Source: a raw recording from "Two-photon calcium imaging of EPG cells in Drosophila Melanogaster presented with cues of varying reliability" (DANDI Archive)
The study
The authors image EPG neurons, the head-direction (compass) cells of the Drosophila central complex, to ask how cue reliability shapes the head-direction signal and how cues are combined and learned.

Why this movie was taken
It is one of many recordings, not chosen for what it shows. A head-fixed adult female (fly 64, 60D05/GCaMP7f) walks on an air-supported ball while a bright stripe rotates in open loop, independent of her turns; its speed, direction and position are not in the file. GCaMP7f brightens with calcium, a proxy for activity. The protocerebral bridge, a row of glomeruli in which each half maps the full circle of directions, runs across the frame. Top: fluorescence, mean of 12 planes. Bottom: rise above each pixel's 20th percentile in the clip; leftover brain movement also shows there. 138 frames, 0 to 29.88 s, about 0.22 s apart, two volumes averaged per frame; depth is lost. Rigid in-plane motion correction, no bleaching correction, fixed contrast, scale unrecorded; view rotated, possibly mirrored. Cumulative heading (degrees), every 1 s from 0 to 27 s: 0 -24 27 60 76 77 119 196 201 202 203 205 205 201 246 268 400 397 465 479 489 536 550 559 541 509 523 519.

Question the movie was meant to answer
How, if at all, does EPG activity along the bridge change over time while the stripe rotates independently of the fly's turns?

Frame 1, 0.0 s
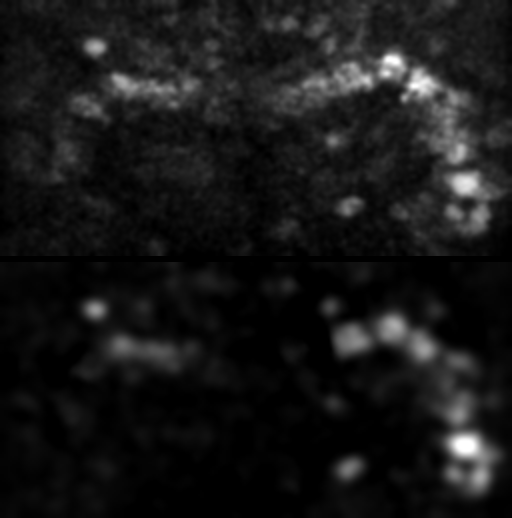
EPG neurons are the fly's compass cells. From other work, each one samples a wedge of the ring-shaped ellipsoid body, where its dendrites lie, and sends an axon to one glomerulus of the protocerebral bridge. Because each bridge half maps the full circle, a single heading should appear as two matched patches of activity, one per half. Recurrent excitation and broad inhibition, partly from Delta7 neurons in the bridge, sustain this bump; PEN neurons shift it as the fly turns, while ring neurons tie it to visual cues. Here the stripe rotates regardless of her turns, so visual and self-motion cues can conflict, and the bump may follow either, compromise or lose its hold.

At the start the compass is active but uneven. In one half, GCaMP7f shows raised calcium in about three neighbouring glomeruli where the bridge bends, plus an intense spot near the lateral end; the other half carries a weaker patch between its middle and its bend. The paired patches fit a bump, probably, with unequal expression or depth explaining the imbalance. The intense spot and isolated round spots off the bridge may be cell bodies or neurites rather than heading signal. One frame cannot show movement or which cue is leading.

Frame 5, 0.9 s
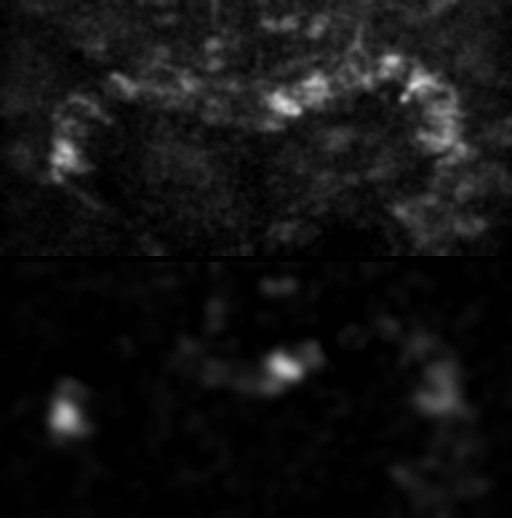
The compass bump travels the same way along both bridge halves and wraps around the circle. In the brighter half, activity first peaks in the three glomeruli at the bend, spreads into the lateral limb, then rises in the medial glomerulus as the bend fades. In the other half the patch weakens and drifts toward the midline while the lateral tip switches on. The ends of each half encode neighbouring headings, so these split patches are probably one bump straddling the map's edge, and the matched shift strengthens the bump reading. Slow GCaMP7f decay may blur the trailing side.

The shift spans several glomeruli, apparently well beyond her roughly 24° net turn by 1 s. PEN drive from that turn alone seems too small, so the rotating stripe, through ring neurons, may be pulling the bump; without its position, internal drift remains possible.

The intense lateral spot and isolated round spots vanished together within one frame, too fast for calcium decay, so they were probably a transient shift in tissue position or focus.

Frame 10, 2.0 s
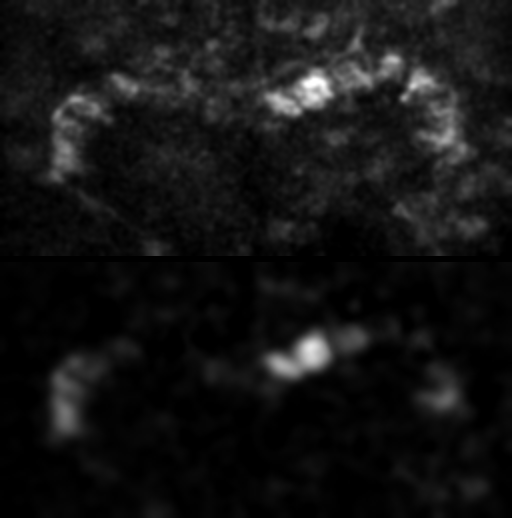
The bump keeps travelling in the same direction along both bridge halves, but more slowly. In the brighter half, the medial glomerulus leads at first, its lateral neighbour overtakes it by about 1.5 s, and the next glomerulus out shows a weak rise only at 2.0 s. In the other half, activity climbs from the lateral tip up the limb toward the bend. The lateral limb of the brighter half fades through 1.7 s, completing the wrap and strengthening the one-bump reading.

The activity peak advances roughly one glomerulus, nominally about 45°. That is close to her 51° turn between 1 and 2 s, yet this turn is opposite in sign to her earlier one, while the bump has not reversed. PEN input with fixed sign and gain therefore cannot explain both intervals; stripe-driven ring-neuron input probably contributes, though drift remains possible.

At 2.0 s the two leading glomeruli dim while the next one out and the lateral limb brighten, all within one frame. Tissue off the bridge stays steady, so this is probably a handoff along the map, with activity briefly spread wider, rather than brain movement.

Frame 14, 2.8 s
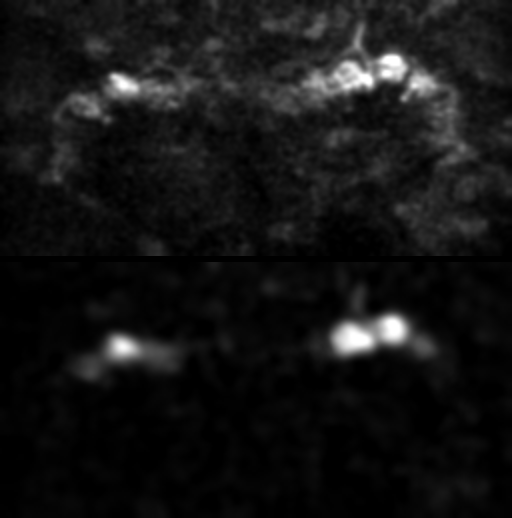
The EPG bump keeps travelling in the same direction and gathers into one compact patch per bridge half. In the brighter half, the two most medial glomeruli fade as the third takes over at 2.2 s; the fourth joins by 2.4 s and matches it by 2.6 s, with a weak rise at the bend by 2.8 s. In the other half, the lateral limb empties while activity passes the bend toward the midline. With the lateral limb of the brighter half dark too, the bump no longer straddles the map's edge, strengthening the one-bump reading.

The bump shifts about one and a half to two glomeruli, nominally 70–90°, mostly by 2.6 s, whereas she turns only about 33° between 2 and 3 s. PEN drive at unit gain falls short, so stripe-driven ring-neuron input probably adds to it, though higher gain or drift could also explain this.

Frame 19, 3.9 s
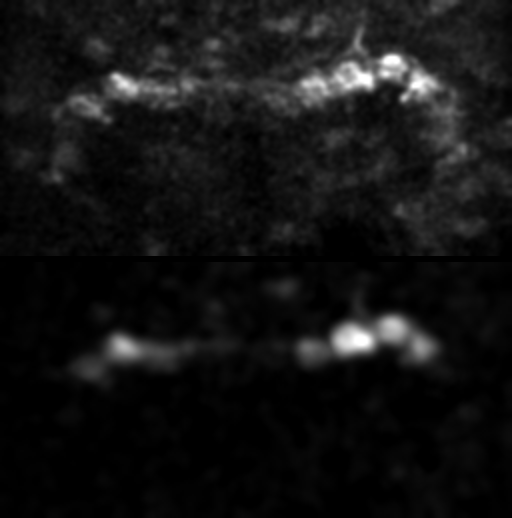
The compass bump stops its one-way travel and swings back, in step across both bridge halves. Up to 3.3 s it still advances: in the brighter half the bend glomerulus climbs to match its two medial neighbours, while in the other half activity spreads toward the midline and the lateral side fades. From 3.5 s this reverses. The bend and then the fourth glomerulus dim, the third becomes brightest, and the second lights up by 3.9 s; in the other half the medial side dims as the lateral neighbour recovers. New calcium on the formerly trailing side means real reversal, not just GCaMP7f decay.

The swing is about half a glomerulus each way, perhaps 20°. She turns only 16° between 3 and 4 s, with the same net sign as before, so PEN drive from that net turn does not explain the return, though a brief counter-turn could be hidden. A steadily rotating stripe alone does not explain it either, weakening the simple stripe-led account. A stripe reversal, conflict between cues or drift remains possible.

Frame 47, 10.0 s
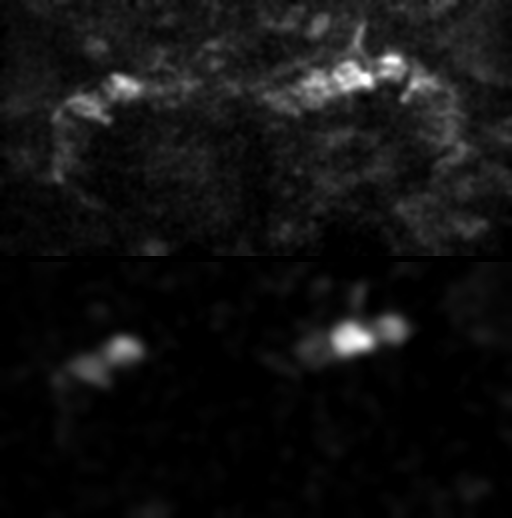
The EPG compass makes the same back-and-forth excursion twice, whatever the fly's walking does. The swing already under way carries on: by 4.6 s the third and fourth glomeruli of the brighter half have dimmed while the most medial one lights up and the bend and limb briefly re-brighten. Activity thus spreads over most of the map before gathering, by 5.0 s, into the two most medial glomeruli and the opposite lateral tip. It advances to the third glomerulus by 5.9 s and the bend by 7.2 s. After 7.6 s it falls back again about two glomeruli, nominally 90°, now more as a slide: the second glomerulus brightens before the most medial while the limb stays nearly dark. By 10.0 s it is back on the third and fourth glomeruli and, in the other half, the bend.

She turns only about 1° from 4 to 5 s and 7° from 7 to 10 s, but 119° from 5 to 7 s; even so, the third glomerulus re-lights 3.7 s and then 3.9 s after its previous onset. PEN drive alone is unlikely to set this timing. Periodic stripe input is more plausible, although a stripe turning steadily one way does not by itself explain the backward swings. Position resembles that at 3.9 s despite her roughly 127° net turn since 4 s, so the bump's offset from walked heading has changed.

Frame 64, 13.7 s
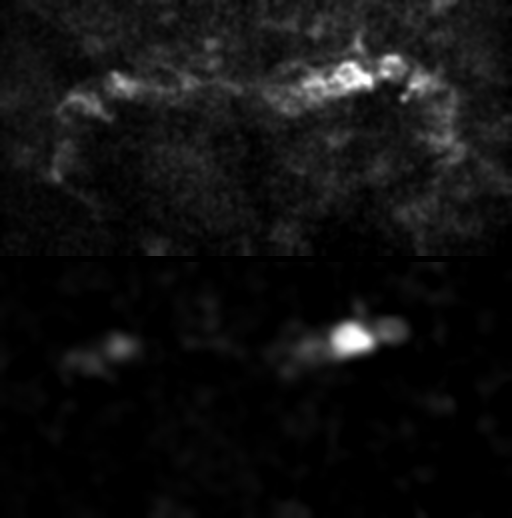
The EPG compass falls back a third time on the same beat, now passing through a dim, flat state. By 10.9 s, activity in the brighter half has edged outward to the fourth glomerulus and, more weakly, the bend. These then fade as the second brightens, and by 11.8 s a dim band runs from the medial glomeruli to the lateral limb, with the other half similarly weak and scattered. New calcium on both flanks means slow GCaMP7f decay alone cannot explain this, so recurrent excitation and inhibition probably selected one heading less firmly, as in the spread at 4.4–4.6 s. By 12.4 s one compact patch per half returns, in the most medial glomeruli and the opposite lateral tip, about two glomeruli away. The second glomerulus brightened before the most medial, so the bump probably moved backward rather than around the map.

She turns only 2° from 10 to 12 s, so PEN turning drive is an unlikely cause; changing stripe input is likelier, and low arousal may explain the weak signal. The bump advances one glomerulus by 13.1 s, and the third glomerulus re-lights at about 13.4 s, 3.7 s after its last onset. A 45° turn falls between 13 and 14 s, but the same step came at 9.7 s with almost no turning, so self-motion is not needed to explain it.

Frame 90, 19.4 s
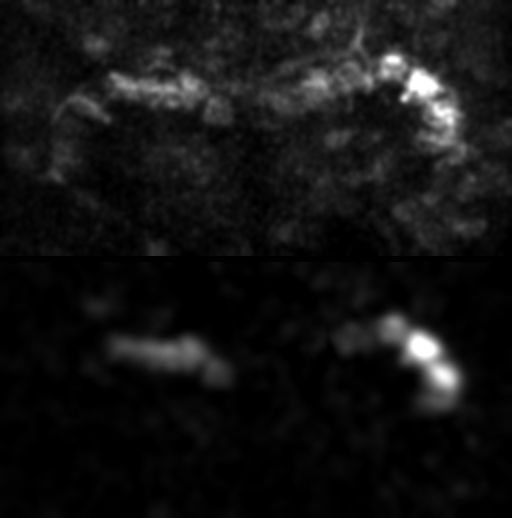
The EPG compass advances, falls back a fourth time, then sweeps on past its usual turning point. By 14.8 s activity in the brighter half has moved from the third glomerulus to the bend, and in the other half toward the midline. At 15.5 s it spans five glomeruli, from the most medial to the bend; by 15.9 s it gathers into the two most medial, plus a brief spot in the lateral limb, while the other half switches on its lateral tip. The second glomerulus brightens before the most medial while the midline side of the other half fades, so the bump moved back rather than wrapping forward. She turns 132° between 15 and 16 s, which may add to the breadth. But her 77° turn of the same sign at 6–7 s accompanied an advance, and earlier fallbacks came with almost no turning, so fixed-sign PEN drive is an unlikely cause.

The bump stays in the two medial glomeruli until about 17 s, and the third re-lights at 17.3 s, on the beat despite that large turn. By 19.4 s activity has travelled through the bend and strongly into the lateral limb, with the other half's climbing its limb and moving toward the midline. The advance to about 18 s matches her 68° turn in size, but the same handoff occurred earlier with little turning, and a further 70–90° by 19.4 s accompanies under 20°. Stripe input therefore probably leads throughout, though drift remains possible.

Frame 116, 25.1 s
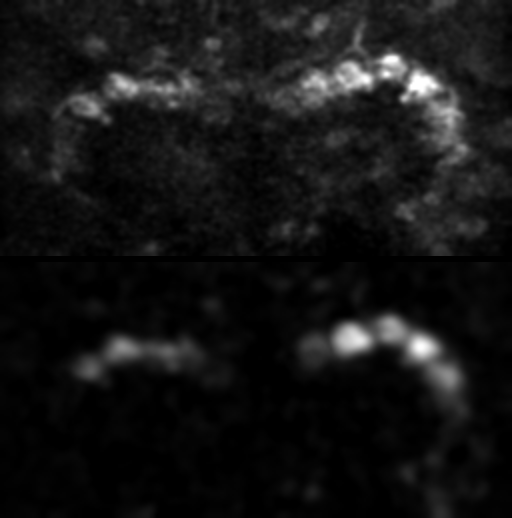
The EPG compass circles its whole map in one direction with little help from the fly's turning. In the brighter half, activity fills the lateral limb at 19.6 s, and the most medial glomerulus lights at 19.8 s before its lateral neighbour, together with the opposite lateral tip. That order shows a forward wrap. The third glomerulus takes over by 21.2 s, then activity reaches the bend by 22.2 s and the lateral limb by 23.6 s. At 24.0 s it straddles the map's edge again, with the opposite lateral tip switching on, and the third glomerulus re-lights at about 24.9 s: one circuit in roughly 3.8 s, about 94°/s, matched in both halves.

Between 21 and 25 s she nets only about 27°, turning 50° back between 23 and 25 s without reversing the bump. PEN turning drive cannot readily explain this; stripe-driven ring-neuron input is the likelier leader, though stripe speed is unknown.

At 24.9–25.1 s the bend, nearly dark moments before, re-lights along with the third glomerulus, and the other half broadens too. Slow calcium decay cannot produce this rise, and tissue off the bridge stays steady, so the compass was probably briefly less selective, or held two competing positions, during the handoff.

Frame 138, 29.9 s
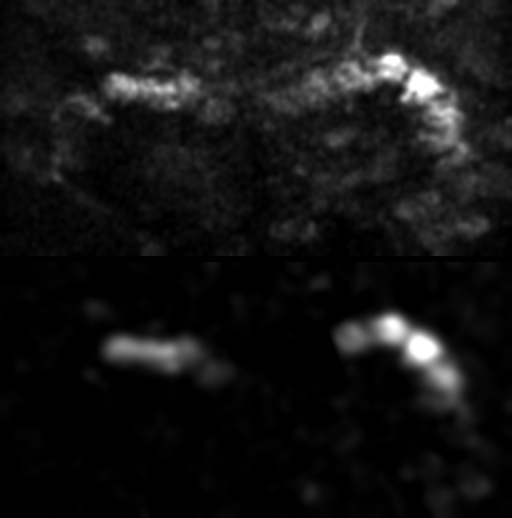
The EPG compass completes another lap in the same direction at nearly the same pace. In the brighter half, activity moves from the fourth glomerulus to the bend by 26.6 s and the lateral limb by 27.5 s. It straddles the map's edge by 28.4 s, with the two medial glomeruli and opposite lateral limb active, and returns near its 25.1 s pattern by 29.0 s: roughly 3.9 s, or 90°/s. By 29.9 s it again peaks at the bend, and the dimmer half matches throughout.

She nets only about 10° from 25 to 27 s, so PEN turning drive cannot readily explain the advance then; her later heading is unknown. Two similar laps favour a rotating stripe acting through ring neurons, though steady internal drift is not excluded.

The broadening also recurs: between 28.4 and 28.8 s the bend re-lights from near darkness as the medial pair fades, before the third glomerulus takes over. Random loosening is therefore less likely than a weak or ambiguous visual input at this phase of the cycle. The earlier fallbacks kept the same beat of about 3.8 s, so they probably reflect a different path between the same stripe-timed positions rather than weaker visual timing.

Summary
EPG neurons hold the fly's heading as a bump of activity, copied in each bridge half. From other work, recurrent excitation and inhibition sustain it, PEN neurons move it with turns (PMC5440168) and ring neurons tie it to visual cues. Here the matched patches wrapped forward around the map in the first second. In each of the next four cycles the bump advanced from the medial glomeruli toward the bend and then fell back (about 3.5–5.0, 7.6–8.5, 11.1–12.4 and 15.0–16.0 s). From about 17 s it circled forward instead, wrapping past the map's edge near 20, 24 and 28 s. At several handoffs activity briefly spread over much of the map (about 4.5, 11.8, 15.5, 24.9 and 28.8 s).

Both styles kept one beat. The third glomerulus lights up anew at about 2.0, 5.8, 9.7, 13.4, 17.3, 21.0, 24.9 and 28.8 s, every 3.8 s and within 0.1 s of a fixed rhythm. A stripe-driven clock acting through ring neurons is the best explanation.

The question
Largely answered. EPG activity changes periodically: the bump returns to the same glomeruli every 3.8 s, about 94°/s when it completes laps. Walking does not set this rhythm. Between successive onsets she turned anywhere from about −24° to +197°, hardly turned at 7–13 s while the cycle continued, and turned 132° at 15–16 s without delaying the 17.3 s onset. Other recordings agree: this same fly, under another open-loop stripe, shows a 2.0 s rhythm with the bump mostly travelling the opposite way; another fly shows 3.9 s, also travelling the opposite way; and a fly with only wind in closed loop shows no such short rhythm. An intrinsic drift rate would not readily give these different, steady periods. This strongly suggests stripe dominance of timing. However, stripe speed and position are missing, so locking is inferred, its phase is unknown, and smaller self-motion effects remain possible.

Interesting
1. The bump fell back in four cycles but wrapped in others (0–1 s and from about 19 s), without losing the rhythm. In the fallbacks the second glomerulus usually lit before the most medial; in the wraps the most medial lit first. The stripe may cross a gap in the display, as in arenas spanning 270° (PMC5328262), and the ring may take the shorter way back; or the inhibitory ring-to-EPG synapses, which change with experience (PMC12724720), may have been retuned. The switch is fairly certain; its cause is speculative. Align cycles to stripe azimuth, then vary the gap or block plasticity.

2. The compass flattened at 11.8 s while she barely turned, yet re-formed on schedule, and similar spreading recurred at other handoffs, including re-lighting of the bend at 24.9 and 28.8 s. Tissue off the bridge stayed steady, so in-plane brain movement is unlikely. The bump may jump between positions, with the old patch fading as the new one rises; slow calcium and frame averaging could exaggerate the overlap. Moderate confidence in the spreading, low in the cause. Image faster with a voltage indicator, and silence ring neurons.

3. The 132° turn coincided with the fourth fallback, but similar fallbacks came with almost no turning, and later timing did not shift. PEN drive may have widened or sped the move without resetting the cycle. Low confidence. Compare many fast turns at matched stripe phases, with and without PEN silencing.

